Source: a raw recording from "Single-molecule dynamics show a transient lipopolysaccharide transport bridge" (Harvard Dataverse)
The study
The authors follow single dye-labelled subunits (LptA, B, C, D or E) of the machine that carries lipopolysaccharide (LPS) from the inner to the outer membrane, in bacteria inferred to be live Escherichia coli. Fast recordings are for tracking, slower ones for spot lifetimes.

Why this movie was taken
It is one of several recordings pooled to compare LptB with and without arabinose induction of LptC(G153R), a mutant with disrupted binding to LptA. This is an uninduced control. Yellow to white: LptB, the cytoplasmic ATPase of the inner-membrane complex (the file name says JF dye; tag and exact dye unknown). Blue: cell bodies from one inverted phase-contrast still taken about 21 s earlier, repeated in every frame; it cannot show change and may be offset. TIRF lights only the side of cells next to the coverslip. 150 frames, 0.10 s apart, 0 to 15.2 s, from the start of a 51 s recording; no stimulus. Spot-rich 30.7 µm crop, 0.080 µm per pixel, smoothed, background subtracted, fixed contrast, no bleach or drift correction. Spots may vanish by bleaching, blinking or leaving the lit zone; some may be dye on the glass.

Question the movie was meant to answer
How do individual LptB spots behave over time in uninduced cells, as a baseline for induced cells?

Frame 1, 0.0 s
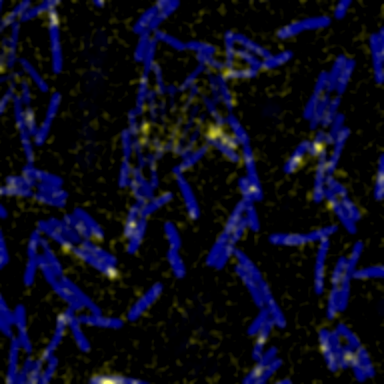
LptB is the ATPase of the LPS export machine. From other work, an LptB dimer sits on the cytoplasmic face of the inner membrane beneath LptF and LptG, and its ATP hydrolysis drives LPS out of that membrane. LPS then passes through LptC and along an LptA bridge across the periplasm to LptD/E in the outer membrane. A bridged complex should be held nearly still by the outer membrane, whereas an unbridged one should drift in the inner membrane, and free LptB should move through the cytoplasm so fast that it blurs. Spot motion and persistence therefore report, indirectly, on LptB's attachments. Because LptC(G153R) is not induced here, these cells give the baseline for bridge assembly.

At the start, labelled LptB is sparse and uneven: many rods carry little signal above background, while others hold one or a few compact spots, some near a pole and some along the side. Such compact spots are probably membrane-bound LptB, though one frame cannot show whether they move. The broad bright patch in the central crowd of cells is larger than a single spot and may be several molecules, a damaged cell or stuck dye. Signal beside the rods is ambiguous, since the earlier cell image may be offset.

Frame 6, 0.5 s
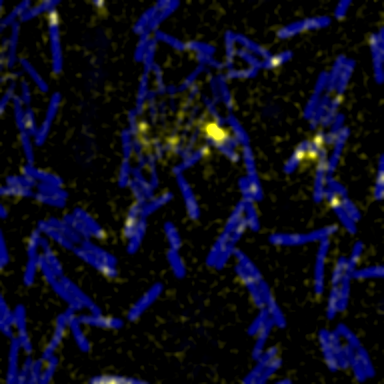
LptB is moving along the membrane in at least one cell within the first half second. Near the tip of the triangle of cells, a spot visible in every frame travels roughly 1 µm along the rod by 0.4 s in steps of no more than 0.4 µm, then pauses. Such a chain of short steps suits one unbridged complex drifting in the inner membrane better than two molecules seen in turn; the pause may be capture or the reach of the cell end. In the bent rod beside the right-hand cluster, one spot persists within about 0.4 µm, which half a second cannot separate from slow drift. Below it, a spot at a cell end brightens by 0.1 s, dims at 0.4 s and is bright again nearly in place by 0.5 s, so its dimming was probably blinking or a brief exit from the lit zone, not release of LptB.

The signal in the central patch roughly doubles from 0.2 s, but stays along the same rod-like strip. New LptB synthesis cannot be that fast; more likely several labelled molecules in one cell entered the lit zone or left a dark state.

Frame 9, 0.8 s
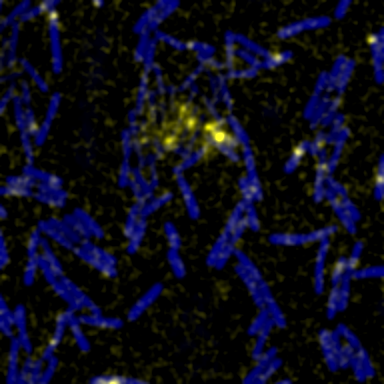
LptB is staying local in some cells and disappearing in others. In the bent rod, one spot again stays within about 0.3 µm through 0.8 s, while its two neighbours in the other arm fade within 0.2 s. So short a stay does not prove a bridge: the inner-membrane protein TonB keeps within a radius of about 0.2 µm in other work (PMC5147803). The lost spots may have bleached, blinked or left the lit zone, so their loss does not show LptB dissociating. The spot that had returned at the cell end below also nearly fades out by 0.8 s. At the triangle's tip, LptB barely moves until 0.7 s, then shifts about 0.3 µm further toward the cell end as it dims, so the apparent capture may be only a pause in its drift.

The central signal splits into two unequal peaks that shift along the same strip, while separate spots appear in the faint cells beside it. Many mobile LptB molecules sharing one densely labelled cell are a likely cause, and they cannot be followed singly.

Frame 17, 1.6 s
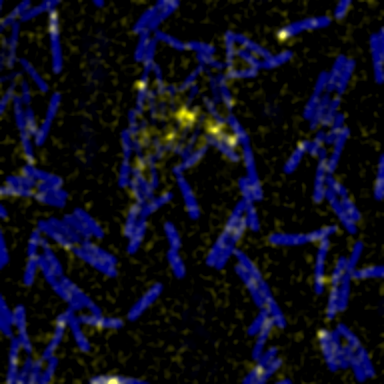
LptB is showing its two extremes: motionless at one pole and drifting in the bent rod. Near the pole of the rod at the upper left, a spot is visible in every frame and stays within about 0.1 µm, as expected for bridged LptB or for dye stuck to the glass. A second spot about 0.8 µm along the same rod comes and goes from 0.9 s and wanders more. In the bent rod, LptB is brightest at 1.0-1.1 s, stays visible to 1.4 s, goes dark at 1.5 s and returns in place, dimmer, by 1.6 s. Over this time it creeps about 0.6 µm up its arm toward the bend, so it is probably an unbridged complex that also blinks.

New spots appear at 1.2-1.3 s on a thin rod beside the central crowd, shifting about 0.3 µm, and by 1.5 s on a rod end beyond the triangle. These are probably molecules entering the lit zone or leaving a dark state, not complexes assembling. The triangle's tip nearly loses its spot by 0.9 s.

In the central crowd LptB peaks rearrange every frame but keep to the same rod-like strip and its faint neighbours, so single molecules cannot be followed there.

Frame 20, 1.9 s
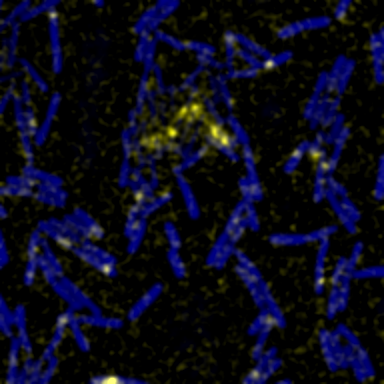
LptB stays local over these 0.3 s at several sites, each brightening and dimming without obvious drift. On a thin rod in the lower-right group, a spot brightens at 1.8 s and stays within about 0.1-0.2 µm through 1.9 s, and one near the end of a rod in the lower-left cluster appears at 1.7 s and stays within about 0.3 µm. Such confinement suits bridged LptB, though slow unbridged complexes would barely move in so few frames. Of the two spots in the upper-left rod, the motionless polar one continues, while its neighbour along the rod is lost by 1.9 s.

In the bent rod, LptB brightens again at 1.8 s and has moved back down its arm, while a second spot appears about 1.4 µm away in the other arm at 1.9 s. Both are visible at once, so they are separate molecules. The thin rod beside the central crowd goes dark by 1.9 s, which may reflect bleaching or blinking, not bridge breakage.

In the central crowd, LptB peaks form an arc that follows two oblique, faint rods, consistent with mobile molecules in neighbouring cells.

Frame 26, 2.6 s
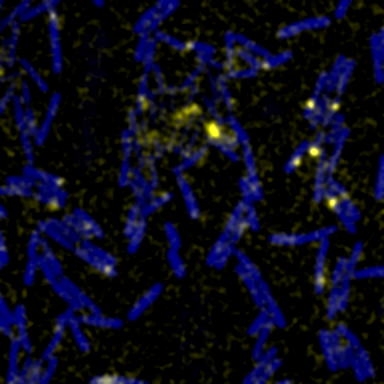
LptB now lasts 0.3-0.5 s or longer at several places in the right-hand cluster, some of it still and some moving. In two neighbouring rods, one spot each stays within about 0.2 µm from 2.2 to 2.6 s, although one dims at 2.4 s. In one arm of the bent rod a spot holds within about 0.4 µm, while in the other arm LptB slides about 0.8 µm toward the cell end by 2.3 s before stopping. At the cell end below, LptB creeps roughly 0.4 µm from 2.2 to 2.6 s. The sliding spots are probably unbridged complexes; the still ones could be bridged, slow or stuck dye.

These spots brighten almost together in separate cells, so chance or a local change in contact with the lit zone is likelier than coordinated assembly. On the thin lower-right rod, and on the thin rod beside the central crowd, LptB signal fades and returns nearly in place, so fading need not mean release.

The central signal gathers into one bright peak within its strip while the faint cells to its left dim. The bright signal in the rod at the lower edge also falls sharply by 2.4 s, perhaps by bleaching.

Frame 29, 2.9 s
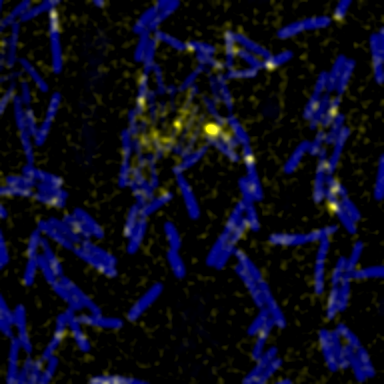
LptB goes dark in the bent rod but keeps moving in its neighbours. Both bent-rod spots are lost or nearly lost by 2.7 s. In the two neighbouring rods LptB does not vanish: one spot dims from 2.8 s while shifting about 0.3 µm, and the other stays visible and slides about 0.4 µm by 2.9 s. Their earlier stillness therefore need not have been bridging. The cell-end LptB is continuously visible, moving only about 0.3 µm. Such unlike fates suit independent bleaching, blinking and drift, and weaken my suggestion of a shared change in contact.

Other LptB molecules become visible: one appears at 2.8 s on the long chain beside the central crowd and stays within about 0.2 µm, and the triangle-tip spot brightens while shifting about 0.4 µm. Neither shows a bridge forming.

In the central crowd, the spots in the faint cells on the left shift and separate by 2.8 s, while the peak in the bright strip stays within about 0.2 µm. This fits several neighbouring cells holding different amounts of labelled LptB, not one object.

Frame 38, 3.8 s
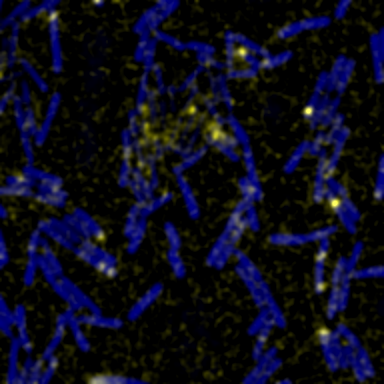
LptB is lingering at the cell end below the bent rod, wandering within about 0.5 µm from 2.9 to 3.8 s. Signal there is brightest from 3.1 to 3.3 s, dims at 3.7 s and recovers by 3.8 s. Its wandering exceeds that of the polar spot at the upper left, which stays within about 0.1 µm, so this is more like slow LptB confined at a cell end than a rigidly bridged complex. The bright phase may be a second labelled molecule, perhaps the partner in the LptB dimer, but contact with the lit zone could also explain it.

At the edge of the right-hand cluster, LptB slides about 0.7 µm by 3.3 s and then stays within about 0.3 µm. At a thin rod's lower end another spot stays within about 0.3 µm, joined from 3.3 s by a separate one about 2.4 µm up the rod. On the long chain, LptB nearly vanishes at 3.1 s, returns in place at 3.2 s, then is lost, so blinking shortens apparent lifetimes. The spot inside the triangle at 3.8 s lies about 2 µm from the fading tip spot and is probably another molecule.

The central strip's peak breaks up from 3.2 s and shifts nearly 1 µm and back, as expected if its molecules are mobile.

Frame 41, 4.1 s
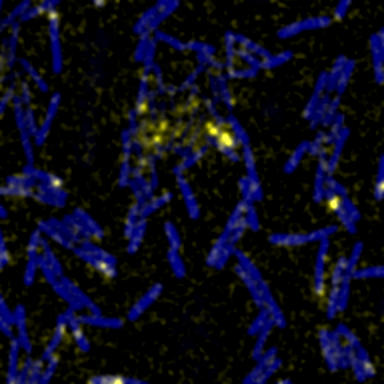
LptB is still present at the cell end below the bent rod, where its spot stays bright and within about 0.2 µm through 4.1 s. Over a second near one place fits a bridged complex or slow LptB trapped at a cell end; its earlier wandering favours the second. LptB at the upper-left pole remains within about 0.1 µm. On the thin lower-right rod, LptB instead creeps about 0.5 µm to the very end of the cell, probably an unbridged complex.

Other LptB spots are lost. The one at the edge of the right-hand cluster fades through 3.9 and 4.0 s, shifting about 0.4 µm, and is nearly gone by 4.1 s, more like withdrawal from the lit zone than one abrupt bleach. The spot inside the triangle also fades out.

In the lower-left cluster, two spots about 0.8 µm apart at a rod end take turns: the outer is the brighter at 4.0 s and the inner at 4.1 s, when the outer is still faintly visible. Two blinking molecules could thus mimic one mobile LptB.

The central strip dims at 3.9 s, then shows two bright peaks, consistent with continued rearrangement.

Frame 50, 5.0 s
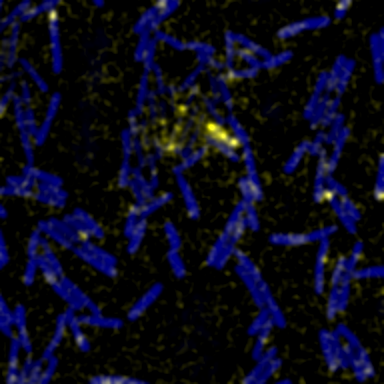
LptB leaves the cell end below the bent rod by drifting away. Its spot slides about 0.7 µm from 4.1 to 4.4 s as it dims, is dark at 4.5 s, and from 4.6 s a spot lies about 0.7 µm from that last position, then stays within about 0.2 µm to 5.0 s. A bridged complex should not slide like this, so the earlier stay was probably loose confinement; whether the new spot is the same molecule cannot be told across the gap. At the rod end near the top right, LptB creeps steadily, roughly 0.7 µm from 4.4 to 4.9 s, as expected for a slow, unbridged complex. LptB at the upper-left pole again stays put, and a spot at the triangle's corner fades after 4.5 s but is back near its place by 5.0 s, probably by blinking.

The bright central signal resolves into two or three peaks that shift along one line about 2 µm long, supporting one rod-shaped, densely labelled cell with mobile LptB.

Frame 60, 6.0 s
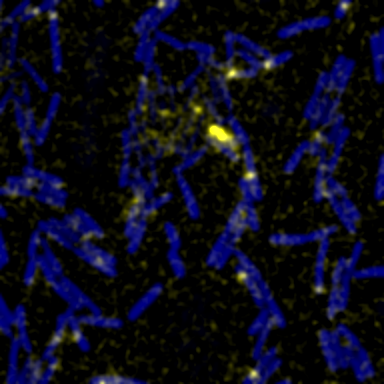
LptB is lingering at discrete sites, most clearly at two corners of the triangle of cells. One spot wanders within about 0.5 µm through this second, despite dimming and recovering; another appears at 5.3 s and from 5.5 s stays within about 0.2 µm. The first moves too much for a rigid bridge and may be slow LptB near a cell end; the second could be bridged. At the cell end below the bent rod, LptB fades at 5.5 s, returns close by at 5.7 s, then is nearly lost, which favours blinking of loosely confined LptB.

On the long chain, two LptB spots about 1.2-1.5 µm apart are visible together at 5.5 and 5.7 s, so they are separate molecules or complexes. Only the lower site is bright at 6.0 s. At the edge of a faint cell beside the central crowd, a motionless spot present from the start goes dark by about 5.8 s, probably bleached; lying off the main cell bodies, it may be stuck dye.

The central strip spreads into three peaks at 5.5 s, then gathers toward one end of the same line, supporting mobile LptB in a densely labelled rod. To its left, two spots stay nearly fixed for about 0.3 s, so some molecules there can be followed after all.

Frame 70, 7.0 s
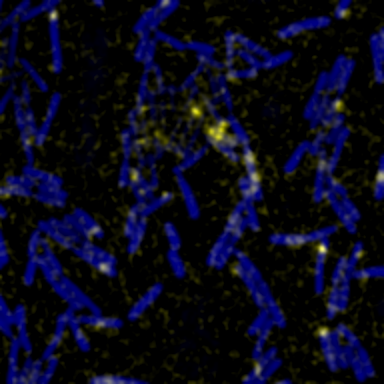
LptB keeps moving within small regions at several sites, and its fluctuations again show that brightness is a poor measure of attachment. At the upper-left pole it persists through 7.0 s within about 0.1 µm, motionless as a bridged complex or glass-bound dye would be. At the cell end below the bent rod, LptB is bright again, peaking at 6.5 s within about 0.3 µm of its earlier place before it is lost after 6.7 s. Another LptB spot visits the lower tip of the bent rod from 6.1 to 6.6 s. At the triangle's lower corner it dims at 6.3 s, recovers while wandering up to 0.5 µm, is brightest at 6.8 s, smears at 6.9 s and is nearly gone by 7.0 s; moving out of the lit zone, blinking or bleaching could all do this.

On the long chain, LptB at two sites about 1.4 µm apart takes turns being brighter at 6.7 and 6.8 s, and both are visible at 7.0 s; these are probably two flickering molecules, not one hopping.

The bright central cell dims sharply after 6.5 s. Its peaks at 6.5 and 7.0 s spread sideways by nearly a rod's width, so an overlapping faint cell probably contributes.

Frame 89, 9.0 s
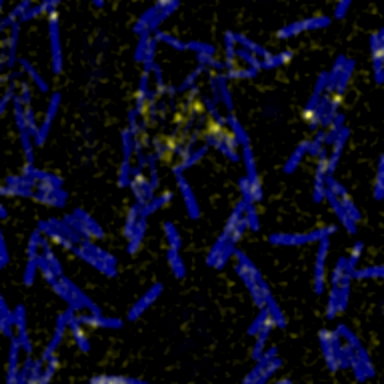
LptB is drifting along the rods in several cells while a few spots stay motionless. At the upper-left pole it remains in place through 9.0 s, and in a rod of the lower-left group a spot settles at 7.1 s and thereafter keeps within about 0.2 µm. In a thin rod of the lower-right group two spots about 2.5-3 µm apart are visible together at 7.7 and 8.0 s, so they are separate molecules. The upper one moves toward its cell end and is lost by 8.4 s, while the lower creeps about 0.9 µm up the rod from 7.4 to 8.9 s, probably an unbridged complex. On the long chain, LptB at the lower site slides about 0.8 µm by 7.5 s onto a dim spot that has not moved since the start. A bright spot at 8.7 s lies between the two earlier chain sites and is gone by 9.0 s, probably a third molecule or one drifting between them. At the triangle's outer tip, LptB shifts about 0.5 µm toward the cell end.

In the central crowd, an isolated spot disappears by 7.7 s and returns nearly in place by 8.4 s, which suits blinking. Several spots across the left part reappear by 9.0 s, so bleaching alone cannot explain that part's fluctuations. The cell outlines there are faint and crowded, perhaps damaged or overlapping cells.

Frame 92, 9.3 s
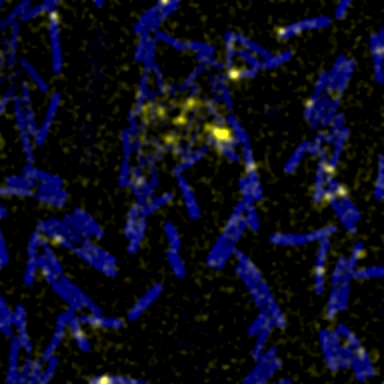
LptB is regaining a site at the triangle's lower corner, where it was lost after 6.9 s. Its signal reappears at 9.1 s smeared along the rod, then is compact about 0.3 µm nearer the corner at 9.2 s and stays within about 0.1 µm. One mobile complex may have been caught there, perhaps by bridging, but two molecules, or one leaving a dark state, would look similar. At the outer tip, LptB fades out by 9.2 s without going farther toward the end.

In a rod below the right-hand cluster, LptB shifts in one direction by about 0.35 µm from 9.1 to 9.3 s, more like slow drift than holding, and two other spots are visible near it in the cluster by 9.3 s. In the left part of the central crowd, one spot stays within about 0.4 µm throughout, so LptB can be confined even there. The densely labelled cell to its right brightens strongly after its peak shifts about 1 µm, so bleaching cannot fully explain its earlier dimming; changing contact with the lit zone or regrouping of molecules is likelier.

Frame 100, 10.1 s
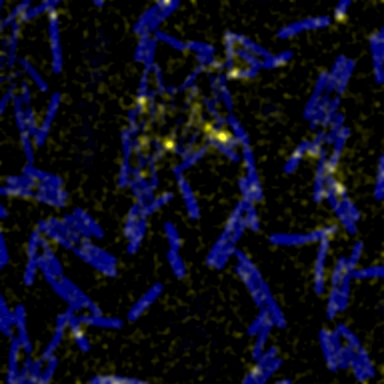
LptB now shows held and drifting behaviour side by side in separate cells. At the triangle's lower corner, the spot regained at 9.2 s stays within about 0.3 µm through 10.1 s, dimming only at the end. At the triangle's right-hand tip, LptB holds within about 0.2 µm from 9.6 to 10.0 s. Both suit bridged complexes, though stuck dye would look alike. LptB in a rod at the right edge instead creeps about 1 µm in one direction from 9.4 to 10.0 s, and a spot in the short rod at the upper right shifts about 0.5 µm toward the cell end from 9.7 s. These are probably unbridged complexes drifting in the inner membrane, far slower than free LptB.

The dye-rich object dims by 9.4 s, then resolves by 9.8 s into two peaks that stay 1.1-1.4 µm apart, so at least two groups of molecules are present. Left of it, one LptB spot stays confined until 9.8 s, then shifts about 0.5 µm while others fade.

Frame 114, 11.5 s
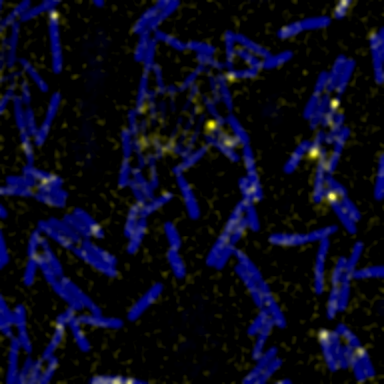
LptB is lingering at several places in the right-hand cluster. In the bent rod, a faint signal at 10.8 s brightens and wanders within about 0.4 µm from 11.0 to 11.5 s, several times more than the motionless spot at the upper-left pole, so it is probably slow LptB confined near the bend, and stuck dye is unlikely. At the cell end below, two LptB spots about 0.9 µm apart are visible together at 11.3 s. Two molecules can therefore occupy this cell end at once, an alternative to one jumping between the sites.

At the triangle's lower corner, LptB dims at 10.2-10.3 s, recovers by 10.5 s and then shifts about 0.7 µm toward the corner by 11.0-11.3 s. This movement argues against a lasting bridge there, or means that one was lost, or that another molecule took over.

In the densely labelled central cell, brightness passes from one peak to the other. The upper peak stays within about 0.3 µm from 11.0 s while its partner dims, so some LptB there is confined, and movement of the whole cell cannot be the only cause of its fluctuations.

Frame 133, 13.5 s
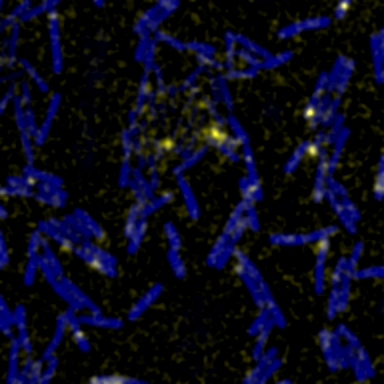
LptB keeps revisiting the same few places, moving within them. In the bent rod it is visible in nearly every frame, usually within about 0.4 µm of one site but straying roughly 0.9 µm at 12.4 s and coming back, as one loosely confined, unbridged complex would. At the edge of the right-hand cluster, a spot appearing at 12.8-12.9 s stays within about 0.4 µm, dims, and brightens again by 13.5 s. LptB at the upper-left pole never fades: it brightens by about half from 11.7 to 12.5 s, then a second spot separates and moves off along the rod by 12.7 s, leaving the first at its old brightness and place. A mobile LptB thus probably paused beside a fixed one. At the triangle's lower corner LptB weakens and is lost after 12.2 s.

The densely labelled central cell and a confined spot about 4 µm to its left are both bright at 12.9 s, weak at 13.2 s and brighter again by 13.5 s. Bleaching cannot explain such recovery; a shared change in contact with the lit zone is possible, as is chance.

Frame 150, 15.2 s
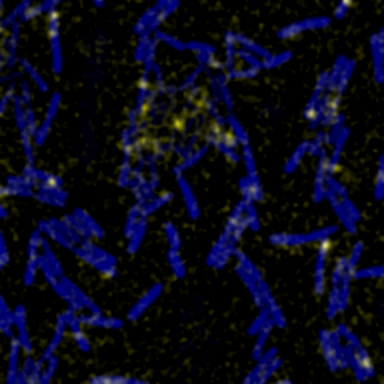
LptB becomes motionless at the upper end of a thin rod in the lower-right group. Its signal is smeared and rising at 13.4-13.5 s, then compact from 13.6 s, and it stays within about 0.2 µm in every frame through 15.2 s, about as still as the spot at the upper-left pole. Other LptB in this rod drifted about 1 µm in similar times, so this is the best candidate here for a complex being captured, perhaps by bridging, although a molecule adhering to the glass side would look alike. At the upper-left pole, LptB persists in place, joined by 15.2 s by a second spot about 1.4 µm along the rod. At the edge of the right-hand cluster, LptB lasts just as long but wanders roughly 0.7 µm.

Other LptB is briefer: the bent-rod spot brightens at 13.8 s and is nearly gone by 14.3 s, and one inside the triangle appears at 14.2 s and is lost by 14.9 s.

The densely labelled central cell dims at 13.8 s while LptB to its left stays bright as two spots, which weakens my suggestion of a shared change in contact. It peaks at 14.6 s, then falls to two weaker peaks by 15.2 s. The uninduced baseline is thus mixed: a few motionless spots, many slowly drifting ones, and brief appearances whose ends need not mean release.

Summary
LptB is the ATPase that powers LPS removal from the inner membrane. From other work, inner-membrane proteins generally diffuse freely but slow when coupled to the outer membrane, as shown for TolA (PMC5852019), so a complex bridged through LptA should be nearly immobile. Here most LptB that lasts long enough to follow is mobile: it typically shifts about 0.3 µm in 0.4 s, and slides along rods, for example 0.7 µm at a rod end near the top right (4.4-4.9 s), 0.9 µm on a thin rod (7.4-8.9 s) and over 1 µm at the right edge (9.4-10.0 s). Some lingers for about a second while wandering 0.3-0.5 µm, as at the cell end below the bent rod (2.9-4.1 s, then sliding away) and a triangle corner (5.0-6.9 s). Only a few spots are motionless, within about 0.1-0.2 µm: the upper-left pole throughout, a lower-left rod from 7.1 s, a thin lower-right rod from 13.6 s and some dim constant spots. Many others last a few tenths of a second, and several return in place. In the faint, crowded central cells, many labelled molecules regroup within rod-shaped areas that do not move.

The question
The movie answers it partly. Uninduced LptB ranges from motionless through loosely confined to drifting, with only slight decline in spot number over 15 s. The motionless case is best seen at the upper-left pole and at 13.6-15.2 s, loose confinement at 2.9-4.1 s, drift at 4.1-4.4, 4.4-4.9 and 9.4-10.0 s, and flicker at 5.5-5.7 s. Staying within 0.3 µm for a second is weak evidence of bridging, because an inner-membrane protein such as TonB is confined to about that range in other work (PMC5147803). Motionless spots fit bridged complexes, but dye on the glass would look alike, and companion recordings of uninduced and induced cells also contain motionless spots, some off the cells. Bleaching, blinking and leaving the lit zone prevent true lifetimes from being read. Without a matched count in induced cells, this movie cannot show the effect of LptC(G153R).

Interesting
1. LptB at the upper-left pole is visible in every frame, without a lasting loss of brightness, while mobile spots come and go beside it; one appears to pause there at 11.7-12.5 s and then moves off. This could be a stable complex, a cluster or stuck dye. Confidence that it is motionless is high; that it is a transport site, low. Unlabelled cells, labelled LptD in a second channel and LptA depletion would test this.

2. On the thin lower-right rod, LptB drifts along the axis at 1.7-4.4 and 7.4-8.9 s, but a spot arriving at 13.4 s is motionless from 13.6 s. This may be capture by bridging, or sticking. Confidence that it is motionless is high; that it is bridging, low. Sparser labelling, faster tracking and LptA depletion would test it.

3. The central cells look faint, and their signal is dense and changeable: an arc at 1.9 s, a row of peaks at 5.0 s and one bright peak at 9.3 s. Yet the brightest part keeps the same position and long axis to about 0.1 µm, so its molecules move, not the cell. Damaged cells may take up more dye, or hold more LptB. Confidence is moderate that these cells are atypical, low on the cause. Simultaneous phase imaging, a viability stain and a tag-free dye control would test this.

